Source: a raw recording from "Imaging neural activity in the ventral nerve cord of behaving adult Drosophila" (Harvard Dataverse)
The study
The authors open the dorsal thorax of adult flies to image nerve cord neurons by two-photon microscopy while the tethered fly moves its legs on a spherical treadmill.

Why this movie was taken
It is one whole trial of many recorded to learn when Moonwalker Ascending Neurons, which project from the nerve cord to the brain, are active. The female fly expresses GCaMP6s (cyan, calcium) and tdTomato (red, activity-independent) in these neurons; overlap is white. Left: x-z cross-section of the neck connective; 0.104 µm/px horizontally, vertical is depth (scale unknown, spots elongated by optics). A dorsal and a ventral pair are labelled, but spots are not identified, may include other axons, and left/right is unrecorded. Cyan rising relative to red reports calcium; shared shifts or changes suggest tissue motion, which is uncorrected. Right: simultaneous infrared side view; yellow is a computed tint marking pixels that moved. 300 frames, 0.821 s apart, 0-245.4 s; each left image averages 2 scans, smoothed, with fixed contrast. One behaviour snapshot per frame, so steps and walking direction are not resolved. No air puff was detected. There is no control group.

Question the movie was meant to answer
Does calcium in these axons change over the trial, and is any change related to what the fly is doing?

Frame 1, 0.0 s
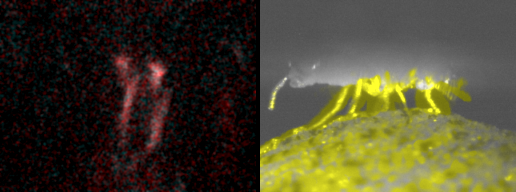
The Moonwalker Ascending Neurons carry signals from the ventral nerve cord, which houses the leg and abdominal motor circuits, up through the neck connective to the brain. They could tell the brain what the body is doing. In earlier work, activating the moonwalker set made flies walk backward, with descending neurons as the main drive and the ascending ones probably helping by inhibiting forward walking (PMC7047666). When such an axon fires, calcium enters and GCaMP6s brightens, then fades over a second or more, so the signal outlasts individual spikes. tdTomato marks the same axons regardless of firing, making the balance between the two the useful measure. The trial asks whether that balance shifts with behaviour.

At the start the axons look quiet or only weakly active: tdTomato dominates two long, bent profiles, with GCaMP6s at a bit under half its level. Each profile could be one axon drawn out by movement during the scan, so dorsal and ventral axons cannot be told apart. Without a baseline, this cannot be called true rest. Meanwhile the fly is already moving, as its legs and the treadmill surface register motion, consistent with walking of unresolved direction. Leg movement alone therefore does not seem to require high calcium here, though one frame cannot settle that.

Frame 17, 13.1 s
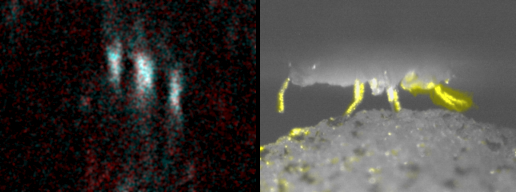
The axons no longer look quiet. GCaMP6s rises sharply against tdTomato by 3.3 s, falls back until tdTomato dominates again at 9.0 s, then jumps to its highest level so far by 10.7 s and is still high now. Because both markers sit in the same axons, this swing in their balance probably reflects bursts of firing and calcium entry. The profiles also bend, split and shift, so individual spots cannot be followed securely, but displacement alone would not change the balance.

Both rises begin while legs and treadmill are moving, and the second precedes the stop by about three seconds. Walking alone still does not predict the signal, because the fly also moves at low GCaMP6s levels. An appendage hanging at the abdominal end swings widely as the second rise peaks, so the axons may follow an abdominal or whole-body action within the movement.

The treadmill is now nearly still and the legs working off the ball are probably front legs, since they lie at the end opposite the abdomen; the fly may be grooming. Calcium at this moment is at least partly left over from firing during the walk.

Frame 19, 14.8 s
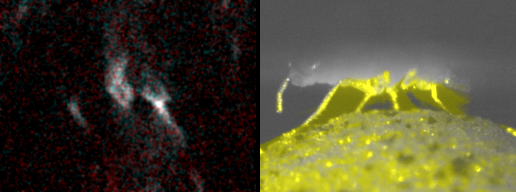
The axons stay calcium-rich through the fly's short pause, then their GCaMP6s advantage shrinks as it moves off. At 14.0 s the treadmill is still and motion is mostly confined to the front legs, yet the two main profiles remain strongly GCaMP6s-positive. Their brightening there is not clearly extra firing, because tdTomato brightens with it, as expected if the axons shifted into better focus.

By 14.8 s several legs and the treadmill are moving, probably a return to walking, and the profiles have dimmed and bent, one of them into a slanting streak. Movement is probably straining the neck connective, so much of the dimming is mechanical. GCaMP6s nevertheless falls further than tdTomato, bringing the two close to balance, which suggests calcium is declining too. Since GCaMP6s fades slowly and the rise began during the earlier walking, the high signal in this pause can be explained as calcium still clearing. It need not mean that standing or front-leg movement drives the axons.

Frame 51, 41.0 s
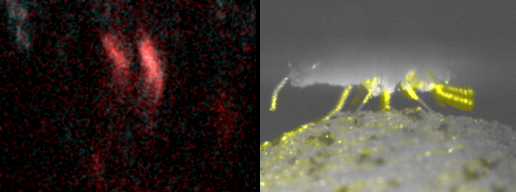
The main axon pair clears its calcium during continuous walking and settles into a low state. GCaMP6s is near its earlier level at 15.6 s, then falls smoothly with a half-time of about 2 s, so that by 23 s tdTomato is about four times stronger in both profiles even as they bend and shift. Smaller neighbouring profiles, possibly other axons, keep a visible GCaMP6s share, so this is not a general failure to detect the indicator. The simplest reading is that firing stopped and calcium was cleared over a few seconds.

The axons then stay low through some ten more seconds of probable walking, a real stand at 34.5-36.1 s, and renewed walking from 37.8 to 40.2 s. Now the treadmill slows and the front legs lift and work ahead of the body, much as near 13 s, without a comparable rise. One profile is slightly paler, but tdTomato is brighter too, so better focus could explain much of that. Walking, stopping and front-leg action can therefore each occur without strong firing, and the axons may follow a particular movement or internal state within a bout.

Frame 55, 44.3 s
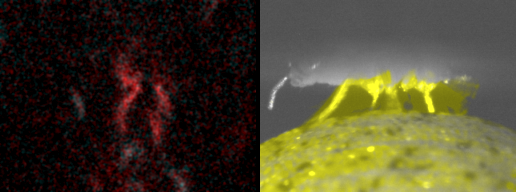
The fly goes from standing with its front legs working to vigorous movement of several legs, and the main axon pair stays low in calcium throughout. The treadmill is almost still at 41.9 s. By 42.7 s the legs are shifting, and from 43.5 s the treadmill surface moves broadly, probably because the fly has started walking. GCaMP6s shows no rise against tdTomato in the two main profiles. The paler centre seen at 41.0 s fades as tdTomato dims too, supporting focus rather than extra calcium.

What changes in the axons is mostly mechanical. They shift deeper as the front legs come down, then thin and kink once the treadmill turns, probably because leg and body forces move the connective during each scan. Neighbouring profiles with a larger GCaMP6s share move with them, so they look displaced rather than newly active.

Starting to move is therefore not enough to raise calcium within the second or so sampled, although a slightly delayed rise could still follow.

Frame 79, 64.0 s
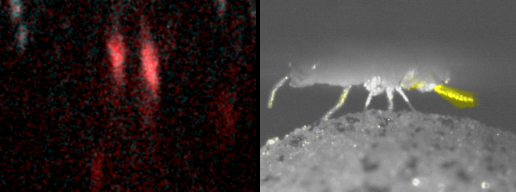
The axons fire together in one clear episode while the fly is walking, and are already recovering when it stops. During probable walking from 44.3 to 56.6 s tdTomato dominates the main pair, apart from a slight rise near 48 s. Between 56.6 and 57.5 s GCaMP6s jumps to match tdTomato, and at 58.3 s it exceeds it in both axons, which by then are fairly straight and separate. The two then decline together, with a half-time of about 1.5 s, to a low state by 64.0 s.

The tdTomato-rich strands among bright profiles at 57.5 s could be the same axons caught by an earlier scan, before the rise, because each image averages two. The joint peak in the next sample makes displaced neighbours an unlikely explanation.

The treadmill stops only at 61.6 s, so stopping did not start this episode. Legs and treadmill look much the same just before and during the rise, although the appendage at the abdominal end begins to move with it. The fly now stands with its front legs working, yet the axons are low and tdTomato is bright, so neither standing nor this leg action sustains firing.

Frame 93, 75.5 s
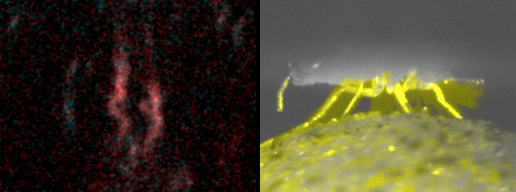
The main axon pair stays low in calcium as the fly lowers its front legs and comes to a real pause, then shows a slight rise in GCaMP6s share when vigorous movement starts. A front leg is on the treadmill by about 69 s, and at 71.4 s the body is almost motionless while tdTomato still dominates both profiles. About twelve seconds of standing therefore brings no rise. Both axons move deeper together as the front legs come down, so posture probably shifts the connective; the GCaMP6s-richer neighbour appearing beside them may have moved into view.

The legs begin shifting at 73.9 s with no clear calcium change. Now several legs and the treadmill move, the appendage at the abdominal end moves too, and the axons kink and turn paler. tdTomato dims while GCaMP6s holds up or rises slightly, which simple defocus would not predict. This could be the start of a response that was absent at the 43.5 s onset, but it is small, and a calcium-richer neighbour blurred into the profiles could look the same.

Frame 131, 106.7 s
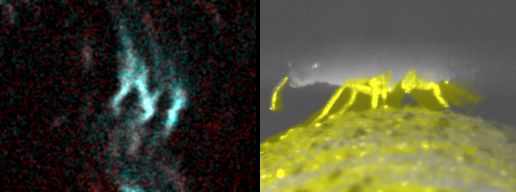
The main axon pair leaves its low state in a strong joint burst and then stays calcium-rich for more than ten seconds. The faint response suspected at 75.5 s did not develop: tdTomato dominates both axons through vigorous movement up to 89.5 s. At 90.3 s, just as the treadmill stops, GCaMP6s share doubles in both axons. At 92.8 s, with the legs shifting but the treadmill turning only weakly, it leaps to well above tdTomato, and it is still high during a brief stand at 93.6 s. Both axons are separate and follow their usual courses, so displaced neighbours cannot explain this.

Walking resumes by 94.4 s. GCaMP6s then rises and sags repeatedly, near balance at 97.7 and 101.8 s and now again far above tdTomato, suggesting repeated bursts added to calcium not yet cleared. The forked shapes now are probably axons displaced during scanning, but every bright segment is GCaMP6s-rich.

Walking again accompanies both states. The appendage at the abdominal end moved around the 90.3 and 92.8 s rises and swings widely now, as it did at 10.7 and 57.5 s, so the axons may follow abdominal or whole-body action rather than stepping itself.

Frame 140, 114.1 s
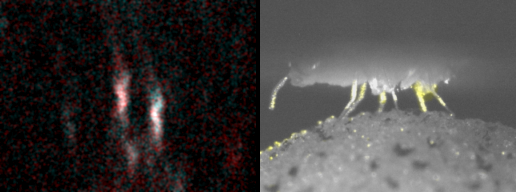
The main axon pair fires again, then returns toward low calcium as the fly stops. GCaMP6s share eases from its 106.7 s peak through 108.4 s, when the treadmill slows sharply, and is still above tdTomato at 109.2 s. It jumps again at 110.0 s and stays high at 111.6 s while several legs and the treadmill move vigorously. It is back near balance at 113.3 s. Now tdTomato dominates one profile and roughly matches GCaMP6s in the other. This steady fall fits calcium clearing after firing ends, and bright tdTomato shows the axons are not simply out of focus. The uneven pair may reflect different residual calcium, indicator levels or overlapping neighbours.

The folded shapes during movement and straight profiles now suggest that the connective relaxes as the legs settle. Vigorous movement accompanies the highest calcium here, but the low state during similar movement at 80-86 s means it is not sufficient. The appendage at the abdominal end moves at 110.0 s, when GCaMP6s jumps, and is nearly still at 111.6 s, when the signal is already falling. That is what a link to the rises would predict, because the indicator outlasts the firing.

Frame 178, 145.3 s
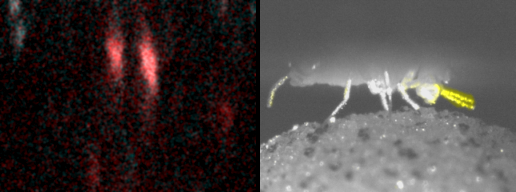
The main axon pair goes quiet, then fires together strongly for several seconds during movement before returning toward low calcium. By 119.0 s GCaMP6s has fallen well below tdTomato in both profiles, so the imbalance at 114.1 s was probably residual calcium still clearing. The pair stays low through about ten seconds of standing and through probable walking from 125.6 to 134.6 s, when movement kinks the axons.

At 135.5 s the treadmill slows for one sample while several legs and the abdominal-end appendage move, and GCaMP6s jumps in both axons. It is higher still at 136.3 s, as walking resumes, and stays above tdTomato until 140.3 s. The profiles are then straight and close to where they stood during quiet standing, making this one of the clearest joint calcium rises. From there it falls with a half-time of about 2 s.

The treadmill stops by 143.7 s, when calcium is already well down. By 145.3 s the fly stands with its front legs extended ahead of it, probably grooming, and tdTomato dominates again. The axons sit shallower, consistent with a posture-related shift. The burst belongs to the movement bout and not to stopping or grooming.

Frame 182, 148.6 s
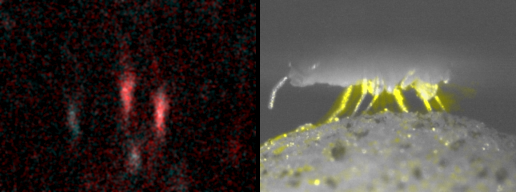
The main axon pair stays low in calcium as the fly ends its front-leg action and resumes probable walking. At 146.1 s the front legs are still off the ball while other legs begin to shift. By 146.9 s all visible legs and the treadmill surface are moving, and the front legs have come down toward the ball. tdTomato dominates both axons throughout. Because GCaMP6s fades slowly, a strong burst should have shown in these closely spaced samples, so this onset supports the one at 43.5 s: starting to move does not by itself drive the pair.

The axons do respond mechanically. They kink and dim with the treadmill's surge, then straighten and brighten deeper than before, probably as the new posture pulls on the connective. Neighbouring profiles with more GCaMP6s share appear beside and below them, more likely carried into the imaging plane than newly active.

The treadmill now slows while the legs still move, much as at 135.5 s, but without a burst. The abdominal-end appendage also stays comparatively quiet here, unlike then. Slowing during movement is therefore not a sufficient cause.

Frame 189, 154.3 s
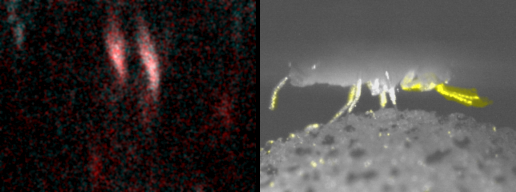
The main axon pair stays low in calcium through another stop and start, then gains a little calcium as the fly changes from probable walking to front-leg action. tdTomato dominates during the movement surge at 149.4 s, which bends and folds the axons, through the near pause at 151.0 s, and when vigorous movement resumes at 151.9-152.7 s. Neither pausing nor restarting visibly drives the pair.

At 153.5 s front legs lift off the ball, the abdominal-end appendage moves, and some profiles gain GCaMP6s share, but three are present, so identity is uncertain. Now the treadmill is still, the front legs extend ahead of the body, and both axons are paler, though tdTomato still leads. tdTomato is bright too, so better focus contributes, but the shifted balance in both axons suggests a modest rise in calcium, far smaller than at 136.3 s.

The pair has moved shallower, as it did with the front legs extended at 145.3 s, when calcium was falling. Posture therefore explains the displacement better than the calcium. The switch of action is a plausible trigger, though a similar switch at 61.6-64.0 s brought no rise, and the axons could be responding to a body action instead.

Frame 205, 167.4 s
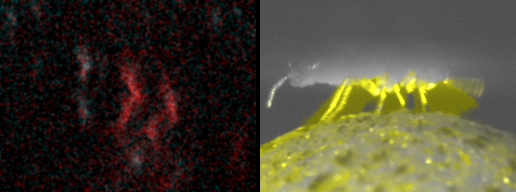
The main axon pair clears its modest calcium rise and then stays low through quiet standing and a new surge of movement. By 156.8 s, as an extended front leg comes down, GCaMP6s has fallen well below tdTomato in both axons, compatible with brief firing that ended around the switch of action. The axons also move deeper, again in step with the leg's posture. tdTomato stays bright through 165.0 s, so focus does not explain the low balance, and a GCaMP6s-richer neighbour beside them shows the indicator is still detectable.

From 158.4 to 165.0 s the fly stands with the treadmill still, yet a compact structure under the front of the body moves intermittently, perhaps a folded front leg or the mouthparts. That local action does not hold calcium high, and the abdominal-end appendage is nearly still.

Now all the legs and treadmill move, bending and dimming the axons without a GCaMP6s rise: another vigorous bout without a visible response.

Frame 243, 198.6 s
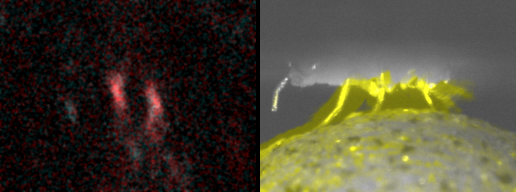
The main axon pair is low at first, then fires together twice while the fly walks. At 172.4 s the treadmill is still and the front legs extend ahead of the body; tdTomato dominates both axons, though both are slightly paler. The pair has again moved shallower, strengthening the link between this posture and displacement. tdTomato still dominates during vigorous movement at 178.1 s.

Between 179.8 and 181.4 s GCaMP6s rises to almost match tdTomato in both axons, then falls until tdTomato dominates by 185.5 s. A second joint rise of similar size begins at 190.5 s, when the treadmill briefly slows and the abdominal-end appendage moves, and peaks at 191.3 s. The bent, paler segment at 193.7 s is the tail of this episode. Both declines have half-times near 2 s, as expected for calcium clearing after short bursts.

The fly is still moving now, probably walking. The axons are straight and bright in tdTomato, much as at 183.0 s, yet GCaMP6s share is lower, so focus poorly explains the rises. The first rise came with no obvious change in treadmill motion and the second with a momentary slowing, so treadmill motion alone does not predict them.

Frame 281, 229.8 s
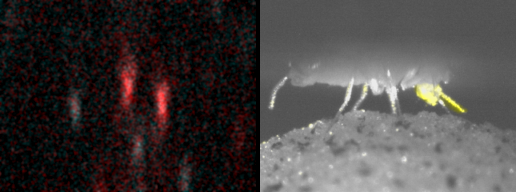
The main axon pair fires together strongly while the fly walks, fires more weakly in a later walking bout, then returns to low calcium. At 200.3 s GCaMP6s jumps in both axons, from well below tdTomato to above it, with legs, treadmill and the abdominal-end appendage all moving. It then declines, and when the treadmill stops at 203.5 s the straight, separate axons are back near balance: the pause catches calcium clearing, not the start of firing. tdTomato dominates again by 206 s and during vigorous movement at 209.3 s, when strain folds and dims the axons.

A weaker joint rise begins at 213.4 s, as the appendage moves during walking, peaks near 215.1 s and has faded by 218.4 s. A small increase at 220.0 s, as the treadmill slows, also fades.

The fly now stands with local front-leg action, yet tdTomato strongly dominates both straight, well-focused axons. The difference from the similar stand at 203.5 s is explained by history: there the fly had fired about three seconds earlier, here it had not. Neither standing nor this leg action needs to drive the axons.

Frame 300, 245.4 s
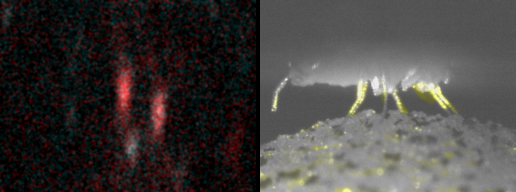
The main axon pair stays low in calcium as the fly alternates walking with one more stand, then nearly stops. Legs and treadmill surge at 232.3-234.8 s, probably walking. From 235.6 to 237.3 s the fly stands with its front legs extended and working, and the axons sit shallower, as in earlier bouts of this posture. Walking resumes by 238.1 s and lasts until 244.6 s, when the axons bend, fork and dim as strain works on the connective. tdTomato dominates throughout. The paler patches at 240.5 s lie in badly distorted tissue, so they are weak evidence of firing. The abdominal-end appendage also moves then without a clear response, so its movement, too, is not sufficient.

Now the treadmill is almost still and the axons are straight and bright again. One is slightly paler, but tdTomato has recovered too, so this is at most a small calcium rise.

Over the trial, calcium does change, in joint episodes that fade over a few seconds. Nearly all began while the fly was moving, often as the appendage moved, and long stands brought none. Yet many similar movements brought none either, leaving a particular body action or an internal state as possible causes.

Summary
Moonwalker Ascending Neurons carry nerve cord signals to the brain. Firing lets calcium in, so GCaMP6s brightens against tdTomato, then fades as calcium is cleared.

The main axon pair spent most of the trial low in calcium, with joint episodes. GCaMP6s share jumped at 3.3 and 10.7 s, at 57.5 s, and at 90.3-92.8 s, after which repeated rises kept it high until about 113 s. It jumped again at 135.5 and 200.3 s. Weaker joint rises came near 181, 191 and 215 s, and a small one at 154.3 s. Isolated declines had half-times of about 1.5-3 s, which fits firing ending and calcium clearing.

The fly alternated between probable walking, standing and front-leg action off the ball, possibly grooming. Vigorous movement bent and dimmed the axons, probably by straining the connective. The trial ended with the fly nearly still and tdTomato dominant.

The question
Calcium very probably changes. Both axons rise and fall together, and the episodes outlast any change of shape or focus.

There is a partial link to behaviour. Nearly every clear rise began while the fly was moving, several in a momentary slowing; the one at 90.3 s coincided with a stop. GCaMP6s exceeded about 0.8 of tdTomato on this display scale in 27% of samples with the treadmill moving, but in 5% with it still, and those followed rises by a few seconds. High calcium in the pauses at 14.0 and 203.5 s was mostly or wholly left over from firing while walking. Standing for ten seconds or more (61.6-73, 115-125, 156-166 s) brought no rise. Movement is not sufficient, however: long walking bouts, such as 23-33 and 77-89 s, passed with low calcium. Walking direction, including backward walking, could not be tested, and no control group exists.

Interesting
First, an appendage at the abdominal end tended to move in the same sample as the rises. Of the 21 sharpest rises, 17 fell among the fifth of samples with most appendage movement, where about 4 would be expected by chance. Two other trials of this fly lean the same way (12 and 8 of 21). Most such movements brought no sharp rise, so this may mark a particular abdominal or whole-body action. I am fairly confident of the association, not of its cause. Tracking the abdomen at full video rate in more flies would test it.

Second, the axons sat shallower when the front legs were extended off the ball (for example 41.9, 145.3, 154.3, 236.4 s) and deeper when those legs were down, whatever the calcium. Posture probably shifts the connective. Passive leg movement in an anaesthetised fly, with volumetric imaging, could test the cause.

Third, the two axons moved in near lockstep, one reading about 13% higher throughout, which suggests shared input plus a fixed difference in indicator level or overlap. A neighbouring profile kept a roughly constant GCaMP6s share while the main pair changed several-fold, arguing against a general optical effect. It may be another neuron or have a different indicator ratio. Faster imaging of singly labelled axons would separate these.

